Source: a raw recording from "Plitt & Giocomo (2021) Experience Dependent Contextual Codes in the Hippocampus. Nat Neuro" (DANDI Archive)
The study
The authors image hippocampal CA1 while head-fixed mice run virtual linear tracks whose appearance can be blended between two extremes (morph 0 and 1), to ask how prior experience affects the representation of position and context. Rare morph mice trained largely on the extremes; frequent morph mice saw all morphs equally often.

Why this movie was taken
One of many sessions, from awake male rare morph mouse R3 (CaMKII-cre hemizygous), running for rewards. Two-photon imaging through a cannula of the pyramidal layer; GCaMP6f in excitatory neurons (AAV-PHP.eB-EF1a-DIO-GCaMP6f) brightens as calcium rises. Left: fluorescence. Right: rise above each pixel's clip median divided by local noise; active cells are bright spots, fine speckle is noise. Clip 0-44.95 s, 140 frames, about 0.32 s apart (5 raw frames averaged, 2x2 binned, rigidly aligned, smoothed over neighbouring frames). Scale not recorded. All laps morph 0: 48 (to 1.2 s), 49 (2.8-17.3 s), 50 (19.1-34.1 s), 51 (from 35.8 s). Rewards: 12.9, 28.6, 43.7 s. Lick bouts: 7.5-11.8, 12.9-14.5, 23.3-26.3, 28.6-30.3, 40.0-45.0 s.

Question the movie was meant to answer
Which cells in the field become active, when, and does their activity bear any relation to track position, running, licking or reward across laps?

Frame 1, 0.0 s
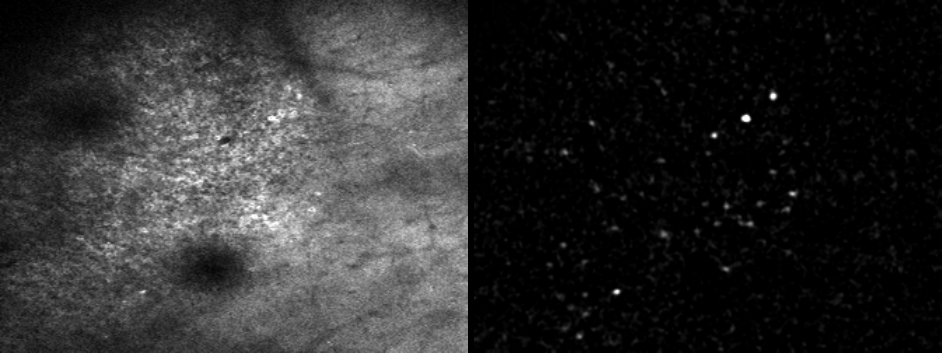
CA1 pyramidal cells, packed as a granular patch of small somata, turn input from CA3 and entorhinal cortex into spikes. Each burst opens voltage-gated calcium channels, and the calcium lights GCaMP6f for roughly a second, outlasting the spikes. Beyond the patch, the smoother tissue with fine threads is probably neuropil, where the curved layer leaves the focal plane. The large dark areas are probably shadows of blood vessels.

In other work, many of these cells are place cells, each firing in a restricted part of a track and staying quiet elsewhere, so a small, changing subset carries position at any moment. Some fire near reward. All laps here are morph 0, so the movie can test whether the same cells return at the same stage of each lap, but not how they respond to a change of context.

The mouse is now finishing lap 48, and activity is sparse. Three somata toward the neuropil edge of the patch are well above their own median, one most strongly, with another active cell far across the layer and a few weaker ones. Most of the visible cells are near baseline. The active cells could be coding the track end, but one frame cannot separate that from calcium lingering after earlier firing, or from chance.

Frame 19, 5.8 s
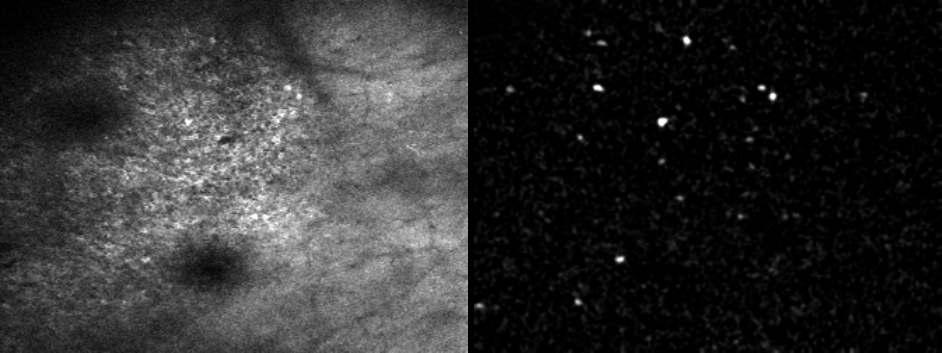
CA1 passes activity between small groups of pyramidal cells as the mouse leaves lap 48 and starts lap 49. The cells bright at 0 s are back near baseline by 1.0 s, so their firing had stopped and calcium was being cleared. A different handful flares at 1.9 s, between laps, so the network is not silent off the track; the mouse is still running, at about 50–60 cm/s. Just after lap 49 begins, few cells are active.

From 3.2–3.6 s a larger set appears, within the first 50 cm or so of the track. Two somata far apart in the layer come on at 3.6–3.9 s and stay bright through 4.9 s. By 5.8 s one is fading, while others have come on. Sustained signal over 1–2 s suggests repeated firing, as expected while a mouse crosses place fields, but a single pass cannot prove it.

Two somata bright at 0 s fire again on lap 49: the far one at 3.2–3.6 s, and one at the neuropil edge now, which argues against purely track-end coding for these cells. Licking has not begun and no reward has come, so neither explains this turnover.

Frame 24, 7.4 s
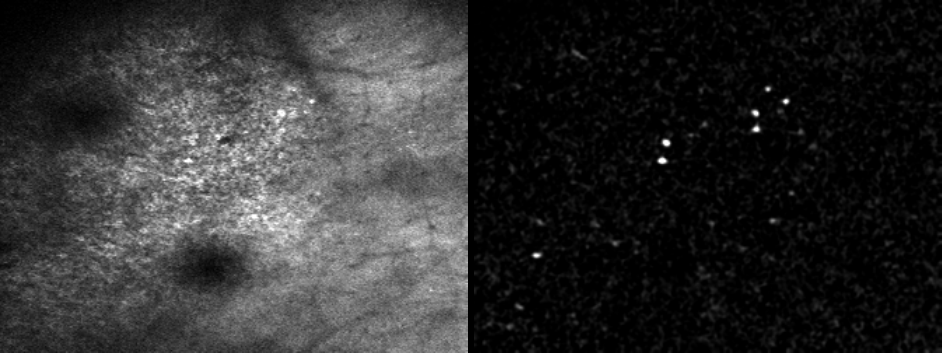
CA1 replaces almost its whole active group within 1.6 s as the mouse moves further into lap 49, as expected if each cell fires over only part of the track. Most somata bright at 5.8 s are fading by 6.5 s and, including the neuropil-edge cell also active at 0 s, close to baseline by 6.8 s. Their spiking has probably stopped, and pumps are clearing the calcium.

One soma in the middle of the patch rises by 6.1 s and stays bright through 7.4 s, longer than a brief burst would explain, so it probably keeps firing. Others join in turn: a cell near the neuropil edge by 6.8 s, then close neighbours of both by 7.1–7.4 s. In other work, neighbouring CA1 place cells code places no more alike than distant ones [PMC12933062], so these pairs may be chance.

Licking starts at 7.5 s. The earlier risers precede it, so licking itself cannot have triggered them; position, reward anticipation or the recorded slowing from about 48 to 24 cm/s remains possible. The latest risers are too close to separate, and lap 50 is the test.

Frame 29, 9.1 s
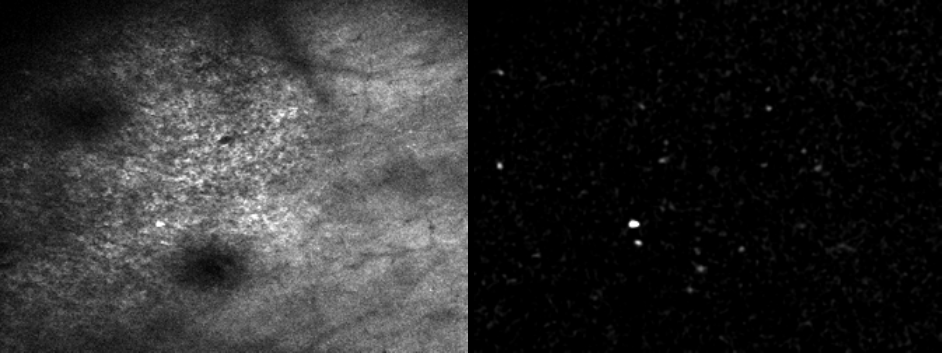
CA1 recruits another group of pyramidal cells just as licking begins, then falls nearly quiet while licking continues. The mid-patch pair stays bright until about 8.4 s and fades by 9.1 s. Its first member, up since 6.1 s, was active for over 2 s, fitting a place-field crossing that simply overlapped the first licks.

About half a dozen cells, scattered from the neuropil edge to the far side of the patch, rise between 7.8 and 8.1 s. This wave follows lick onset closely, but smoothing blurs onsets by about a frame, so position, anticipation and licking all remain possible. Most are dimming by 8.7 s and weak by 9.1 s, so they do not follow licking as a sustained state. Beside the large vessel shadow, one soma rises by 7.8 s and a close neighbour by 8.4 s; at 9.1 s the neighbour is the strongest cell left and the first is waning, so the two fired in sequence.

The mouse has already slowed to about 24 cm/s and holds that average through the wave and the lull, so slowing does not readily explain the quiet. A sparsely coded stretch, near 240 cm, is more likely.

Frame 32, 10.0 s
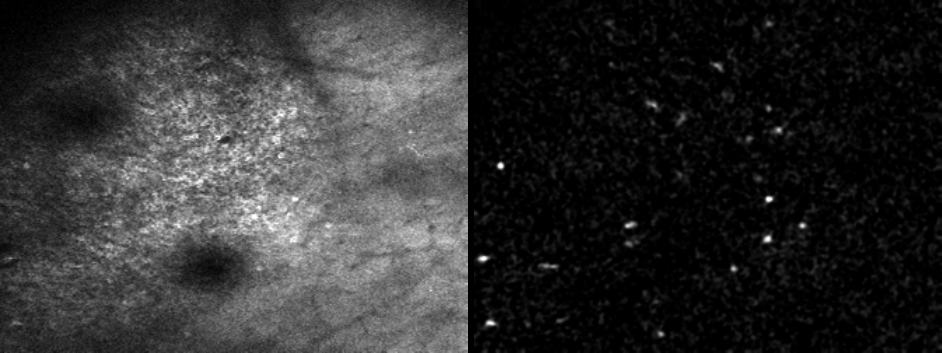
CA1 ends its lull while licking continues, so licking alone does not hold the network quiet; with average speed steady near 24 cm/s, passage out of a sparsely coded stretch at about 250 cm is the likelier reason. The strong soma beside the vessel shadow fades gradually from 9.1 to 10.0 s, as expected if its spiking has tapered off and calcium is being cleared.

New pyramidal cells come on in turn along the neuropil side of the patch. One flares by 9.4 s and is fading at 10.0 s, a brief burst. A second, and another just into the neuropil, are bright from 9.7 s, and a further soma joins at 10.0 s. At the far margin, a soma that fired at 8.1–9.1 s comes on again at 10.0 s, so one cell can be active at more than one stage of a lap. This staggering fits successive place fields better than one shared lick-driven trigger, though reward, still about 3 s away, could be anticipated.

Streaked and irregular spots at 10.0 s, with stronger background speckle, suggest slight tissue movement, so I would not count the weaker ones as firing.

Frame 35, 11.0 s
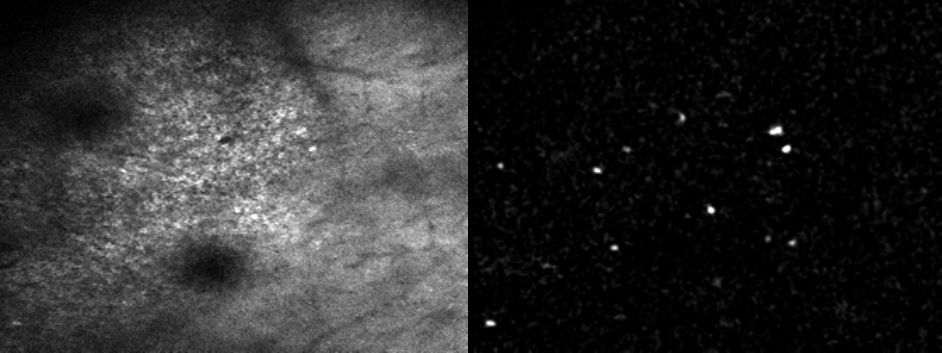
CA1 hands activity to a new group of pyramidal cells while the mouse keeps licking, so these cells divide the lick bout in time and do not simply report it. The two somata bright along the neuropil side at 10.0 s fade in turn, one by 10.3 s and the other by 11.0 s, as their calcium is cleared.

Higher along the same edge, a double spot, probably two touching somata, grows from weak at 10.0 s to strong by 10.7 s and holds. A close neighbour joins by 10.7 s, and a soma deeper in the patch by 11.0 s. Another, near the vessel shadow, rises by 10.3 s, peaks at 10.7 s and is already waning.

This order fits overlapping place fields, but time since licking began or nearness to reward would give the same sequence on one lap. Background speckle has settled while these spots persist in place, so tissue movement is an unlikely source for them.

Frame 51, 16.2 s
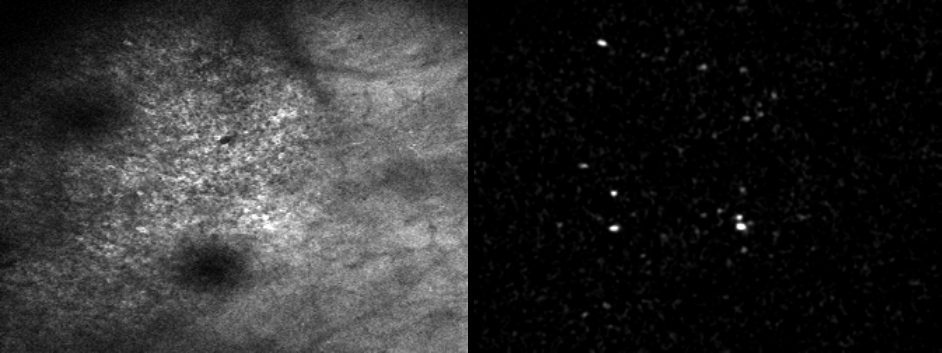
CA1 falls almost silent around reward consumption, then recruits a new group before the lap ends. The edge cells bright at 11.0 s have dimmed by 12.0 s, when another edge soma, which also fired at 9.4 s, is strong. By 12.6 s, a different scattered set is active, including two somata near the vessel shadow and one at the far margin of the layer that already fired at 8.1 and 10.0 s. They precede the reward at 12.9 s, so its delivery cannot have triggered them; position or anticipation could.

After reward, two other edge somata are bright at 13.6 s. Both are still visible at 14.6 s, one only faintly, and at 15.2 s no cell stands out. Drinking and licking therefore do not strongly recruit this field. The mouse stopped near 330 cm, its speed averaging about 6 cm/s from 12 to 14 s, so it lost the running with which place-cell rates rise in other work [PMC6029848].

At 16.2 s, with licking over, a neighbouring edge pair and three distant somata are active. The mouse is running again, near 380 cm, so renewed crossing of place fields fits better than a synchronous burst at rest. Lap 50 can test whether the lull returns.

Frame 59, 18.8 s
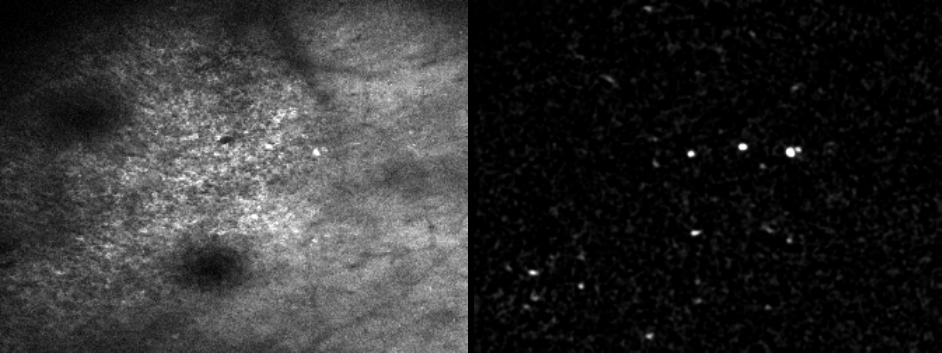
CA1 keeps changing its active group through the end of lap 49 (17.3 s) and the gap between laps, so the network still fires when the mouse is off the track. A third edge soma joins the neighbouring pair at 16.5 s; by 17.1 s the pair has faded and only the newcomer remains, moderately bright. At least four cells active at 16.5–17.1 s, this newcomer among them, also fired as lap 48 ended, so part of the field returns at the same stage of the lap.

Little is strong at 17.5 s. By 17.8 s scattered cells are active, including one just into the neuropil that wanes by 18.8 s. This cell and about seven others in the gap also fired in the previous gap, around 1.3–3 s, in much the same order. Two more somata, one in the patch and one at its neuropil margin, are strong by 18.4 s and hold, but were not part of that earlier group. The margin cell stands out even in raw fluorescence, suggesting a large burst.

No licking or reward occurs here, and the mouse runs at 60–65 cm/s, so this is not activity at rest. The returning cells may code the gap, time since the lap ended or the coming start.

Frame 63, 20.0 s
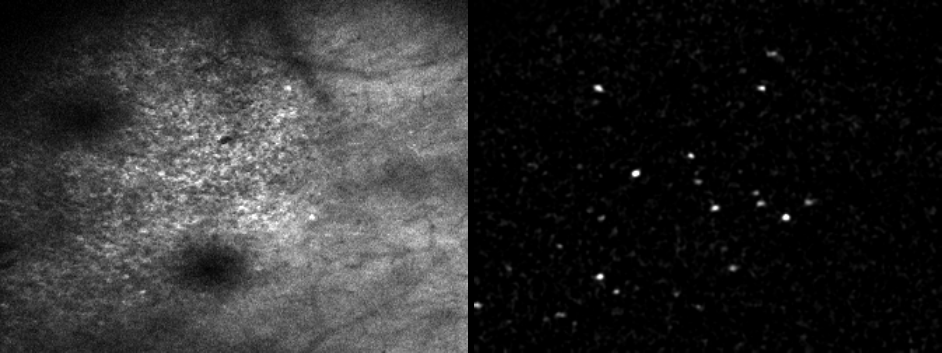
CA1 drops its gap-active cells as lap 50 begins (19.1 s) and recruits its early-lap group over the next second. The margin cell and its partner in the patch are still bright at 19.1 s, fading at 19.4 s and gone by 19.7 s, so their firing probably stopped around the start of the lap. Two other gap cells outlast them. One, which also spanned the start of lap 49, remains strong through 19.4 s and then fades, and the other is still visible at 20.0 s, so lap onset is not a single reset for every cell.

A neuropil-edge soma rises by 19.4 s and holds to 20.0 s, bright enough to see in raw fluorescence. A soma deeper in the patch follows at 19.7 s, and several scattered cells join by 20.0 s. At least seven of these, including the edge soma, are the very cells that came on in the first part of lap 49, most starting within about 30 cm of the same place. Return of individual cells to the same stretch of track, without licking or reward, is what place fields predict, though the two laps were run at similar speed, so time since lap start would predict it equally well.

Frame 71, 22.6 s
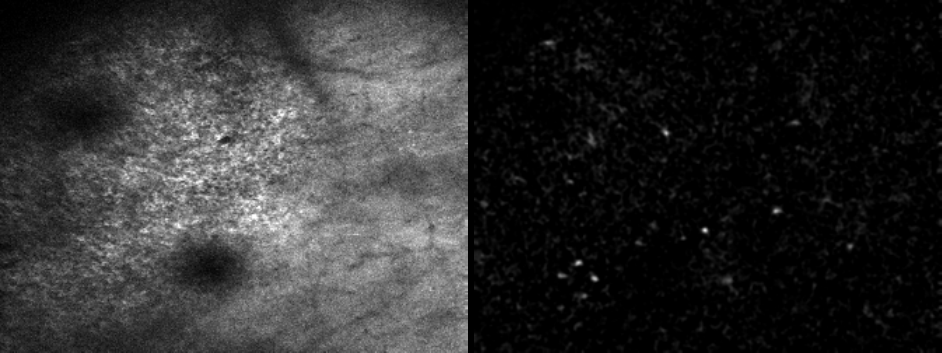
CA1 brings its early-lap-50 activity to a peak, then passes it through a chain of briefly active pyramidal cells into a lull before licking starts. The scattered group is strongest around 20.4 s, when a mid-patch soma peaks, but most of its members are dim or gone by 21.0 s. One soma on the far side of the patch lasts until 21.3 s, so these cells do not switch off together.

A neuropil-edge soma is bright at 21.0 s, and two others near that edge are weak at 21.3 s and strong at 21.7 s. By 22.3 s both are fading and two different somata stand out nearer the vessel shadow. Several cells of this chain also fired in the first 3.5 s of lap 49, near the same places, which supports short, overlapping place fields. The match is partial: one of the edge cells at 21.7 s had instead fired as laps 48 and 49 ended.

At 22.6 s only weak spots remain, though stronger background texture suggests tissue movement or a focus shift that could hide some activity. Licking begins at 23.3 s, so it cannot cause this lull. It starts near 190 cm as the mouse slows to about 24 cm/s. Lap 49's lull came near 240 cm at that same speed, so neither slowing nor one exactly fixed quiet place accounts for both.

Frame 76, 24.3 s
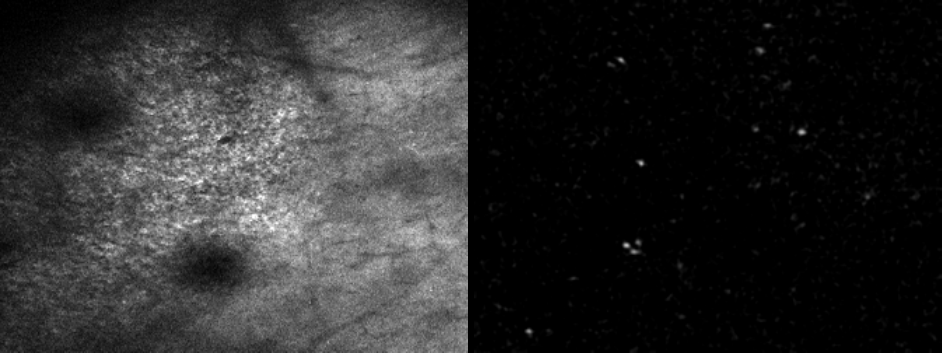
CA1 ends its brief lull around the start of licking, when a soma beside the large vessel shadow fires strongly. It is already bright at 23.0 s, peaks at 23.3 s as licking begins, and wanes through 24.3 s. Its rise appears to precede the first lick, though smoothing leaves about a frame of doubt. A close neighbour becomes clear by 23.6 s and a third touching spot by 24.3 s, so the cluster is recruited in steps.

Other cells join separately. A neuropil-edge soma flares at 23.6 s and has faded by 24.3 s, a mid-patch soma holds from 23.9 s, and another edge cell appears at 24.3 s. Such staggering fits short place fields better than one lick-driven trigger. Background texture has settled while these spots persist, so they are probably firing.

Two of these are cells that also came on near lick onset in lap 49: the neighbour in the cluster and the last edge cell. The leading soma was not part of that earlier wave, and the other soma that fired beside the shadow then has not returned. The return is therefore partial. Position, anticipation and licking coincide again for the cells that did come back.

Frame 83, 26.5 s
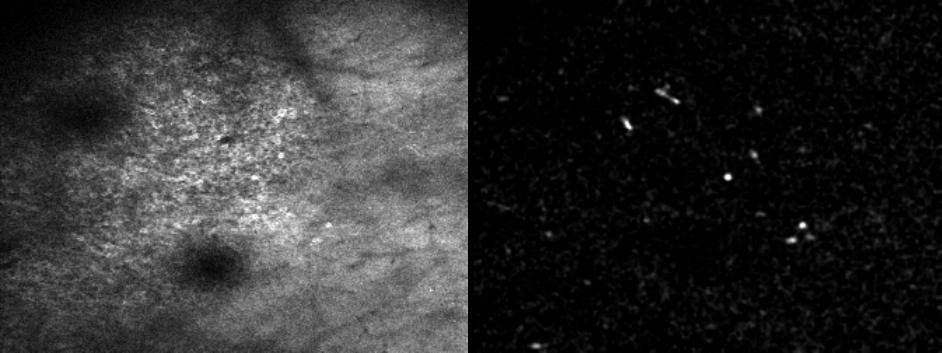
CA1 reaches a broad peak of activity in mid-bout, then passes it to a smaller group as licking ends at 26.3 s. At 24.9–25.2 s about half a dozen separate pyramidal cells are strong together: one of the cluster beside the vessel shadow, a neuropil-edge soma, one inside that edge, one in the tissue beyond the shadow, and two at the far margin. Several show in raw fluorescence, so they probably fired sizeable bursts. The cluster cell and the edge soma also fired around lick onset on lap 49, about 25–40 cm earlier on the track; the others were not in that wave.

They do not share one time course. The cell beyond the shadow is gone by 25.9 s while the far-margin pair stays strong. A near neighbour of the fading inner-edge soma appears at 25.9 s and holds through 26.5 s, as do two cells in the neuropil. Streaks at 26.2–26.5 s could be dendrites or slight movement.

Lap 49 was nearly quiet at this same delay after lick onset and before reward, about 1.6 s and 3.7 s, so neither timing sets the activity level. Track position fits better: at similar speed, activity recovered near 250 cm on lap 49 and near 240 cm here.

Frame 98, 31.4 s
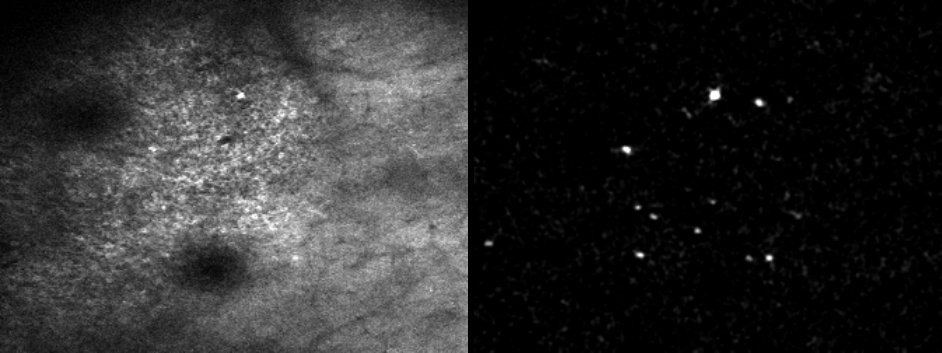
CA1 falls nearly silent around the second reward and recovers after licking stops, repeating lap 49's sequence and answering that earlier test: the lull returns. Between lick bouts, scattered pyramidal cells are active, several bordering the large vessel shadow at 27.2 s. One of these persists at 28.1 s, joined by another beside the shadow and one at the layer's far margin. Only one mid-patch soma matches lap 49's last seconds before reward, near 320 cm both times; the far-margin and shadow-side cells are different ones, so this stretch is coded less repeatably than the track's start.

By 29.1 s, about 0.5 s after reward, one far-side soma dominates. It was not evident at 28.1 s and stays bright through 30.7 s, so it could respond to reward or drinking, or fire at the stopping place. The mouse stands near 330 cm, averaging about 3 cm/s. Lap 51 can test this cell.

As licking ends, three cells that had fired just before the stop, including one beside the shadow, light up again at 30.4–30.7 s. Place fields straddling the stop, silent while the mouse stood, would do this. At 31.4 s about ten cells are active, one strongly enough to show in raw fluorescence, and the mouse is running again, which makes a synchronous burst at rest less likely.

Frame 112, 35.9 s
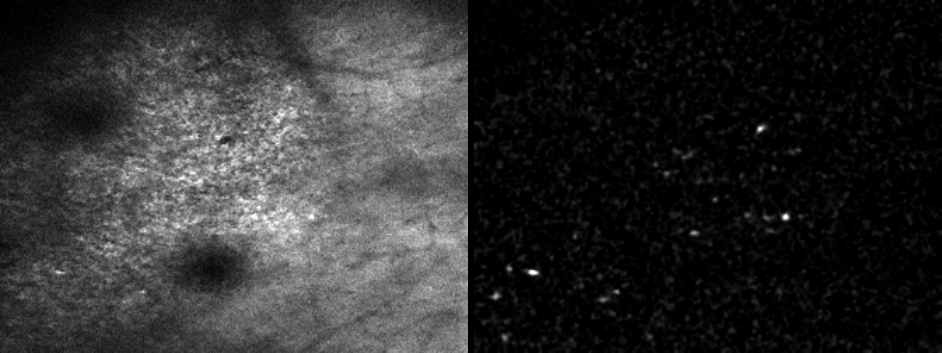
CA1 passes activity through successive groups as the mouse runs out of lap 50, speeding from about 30 to over 60 cm/s, so the recovery is renewed running and not a burst at rest. The strongest soma at 31.4 s is still bright at 32.0 s, when two patch cells near the large vessel shadow join. All three have dimmed by 33.0 s, leaving another patch soma and two neuropil-edge somata dominant. Those two edge cells are the ones that were bright at 0 s near the end of lap 48, again past 400 cm. They are waning by 33.6 s, as expected if firing has stopped and calcium is being cleared.

A soma at the neuropil margin spans the lap end (34.1 s), visible at 33.6 and 34.3 s. One inside the edge, weak at 34.3 s, is strong by 35.2 s alongside a mid-patch soma; both drop away as lap 51 begins. These two, and a third soma near the edge, have now fired in all three gaps, at the same stage each time. The gap therefore has its own repeatable group, without licking or reward.

One edge soma persists into lap 51. A far-margin soma, already on at 35.2 s and also active in the previous gap, is strong at 35.9 s, so lap onset alone did not start its rise.

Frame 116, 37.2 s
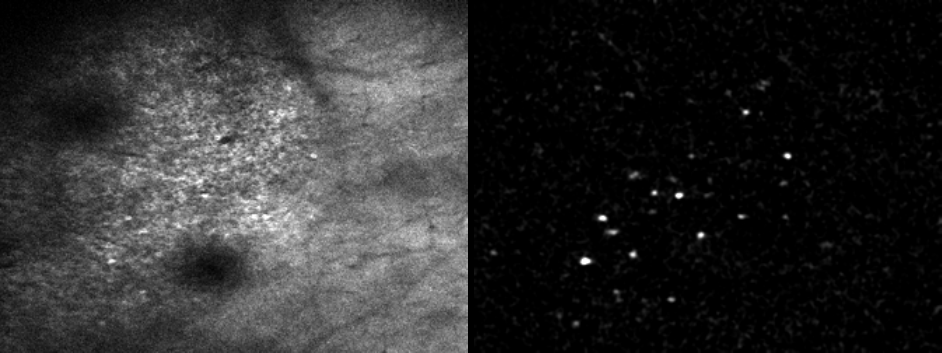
CA1 builds up its early-lap group over the first 1.4 s of lap 51, the third lap in a row to gain active cells about 1 s in, and many are the same cells. The far-margin soma and the edge soma left from the gap drop sharply by 36.2 s. A different edge soma rises with the lap start at 35.9 s, stays strong to 36.9 s and is fading by 37.2 s; it did the same on laps 49 and 50.

Others arrive in steps. A touching mid-patch pair and a soma beyond the large vessel shadow are bright by 36.2 s, and two far-side somata by 36.5 s. The pair is already fading at 36.9 s, when another mid-patch soma and one far-side cell become strong. At 37.2 s those two hold, the soma beyond the shadow has dimmed, and another edge cell is bright. The soma beyond the shadow fired near 45 cm on all three laps. Nearly half of this build-up matches earlier laps; the rest is new to this stage.

Licking is nearly 3 s away, so it cannot drive this. Returning cells at matching places are good evidence for lap-locked, place-like firing, but the laps start at similar speed, so time since running onto the track is not excluded.

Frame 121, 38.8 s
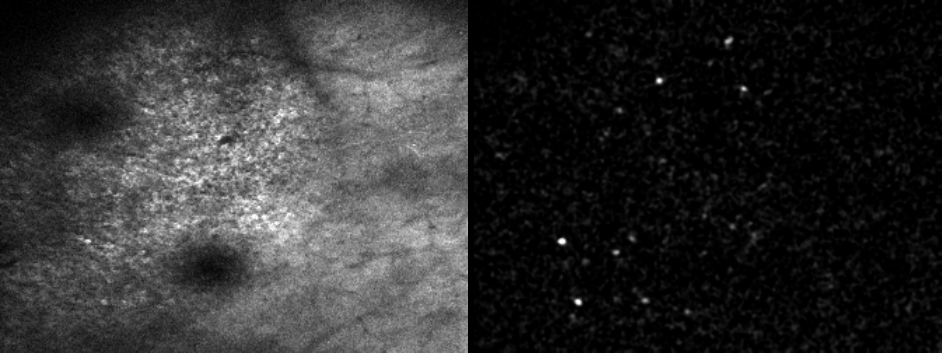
CA1 ends its early-lap-51 peak with a staggered decline, then hands activity to a smaller group before licking begins at 40.0 s. About a dozen pyramidal cells are active at 37.2 s. A mid-patch soma dims by 37.5 s just as a nearby one strengthens, but most of the group is weak or gone by 37.8 s. One far-side soma stays bright to 38.5 s and fades by 38.8 s, so no common signal silences every cell at once.

Replacements begin before that soma stops. Its neighbour appears at 38.2 s and is strong enough by 38.5 s to show in raw fluorescence. At the opposite end of the patch, two nearby somata peak in turn, and another far-side soma is bright at 38.8 s.

That last soma fired at this stage on laps 49 and 50 too, peaking at about 140, 156 and now 160–170 cm, as a place field would. Lap 50 also thinned about 2 s in. Activity is therefore tied to lap progress in individual cells, not just in overall level, although many cells here did not return and time since lap start still runs alongside position.

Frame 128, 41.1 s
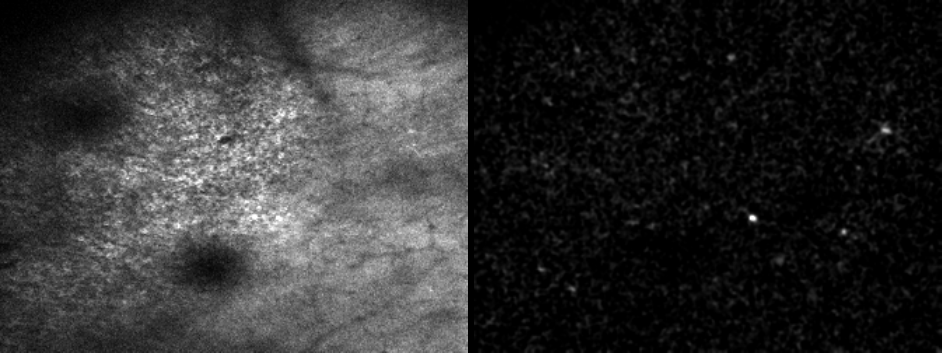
CA1 passes activity through another group of cells, then falls nearly silent soon after licking begins at 40.0 s. Of the two far-side somata bright at 38.8 s, one is waning at 39.1 s while the other holds to 39.5 s. A soma at the opposite end of the patch and a mid-patch soma are strong by 39.5 s, and only the latter remains strong at 40.1 s. This mid-patch cell is the long-lasting one of lap 49, firing again near 190 cm after skipping that place on lap 50, so its field, if it is one, is unreliable from lap to lap. A short elongated signal near the patch margin, also visible in raw fluorescence, lasts from 39.5 to 40.1 s. It could be calcium in a dendrite or two touching cells.

By 40.4 s only a few fading spots remain. One neuropil-edge soma then rises at 40.7 s and is strong at 41.1 s, with a diffuse spot in the neuropil that tissue movement could explain.

Laps 49 and 50 gained cells around lick onset, so this decline argues against licking as a consistent driver. The lull lies near 215–230 cm, between the starts of the earlier two (about 240 and 190 cm), so a sparsely coded middle stretch is plausible. Speed is also falling, from about 33 to 21 cm/s, and could add to it.

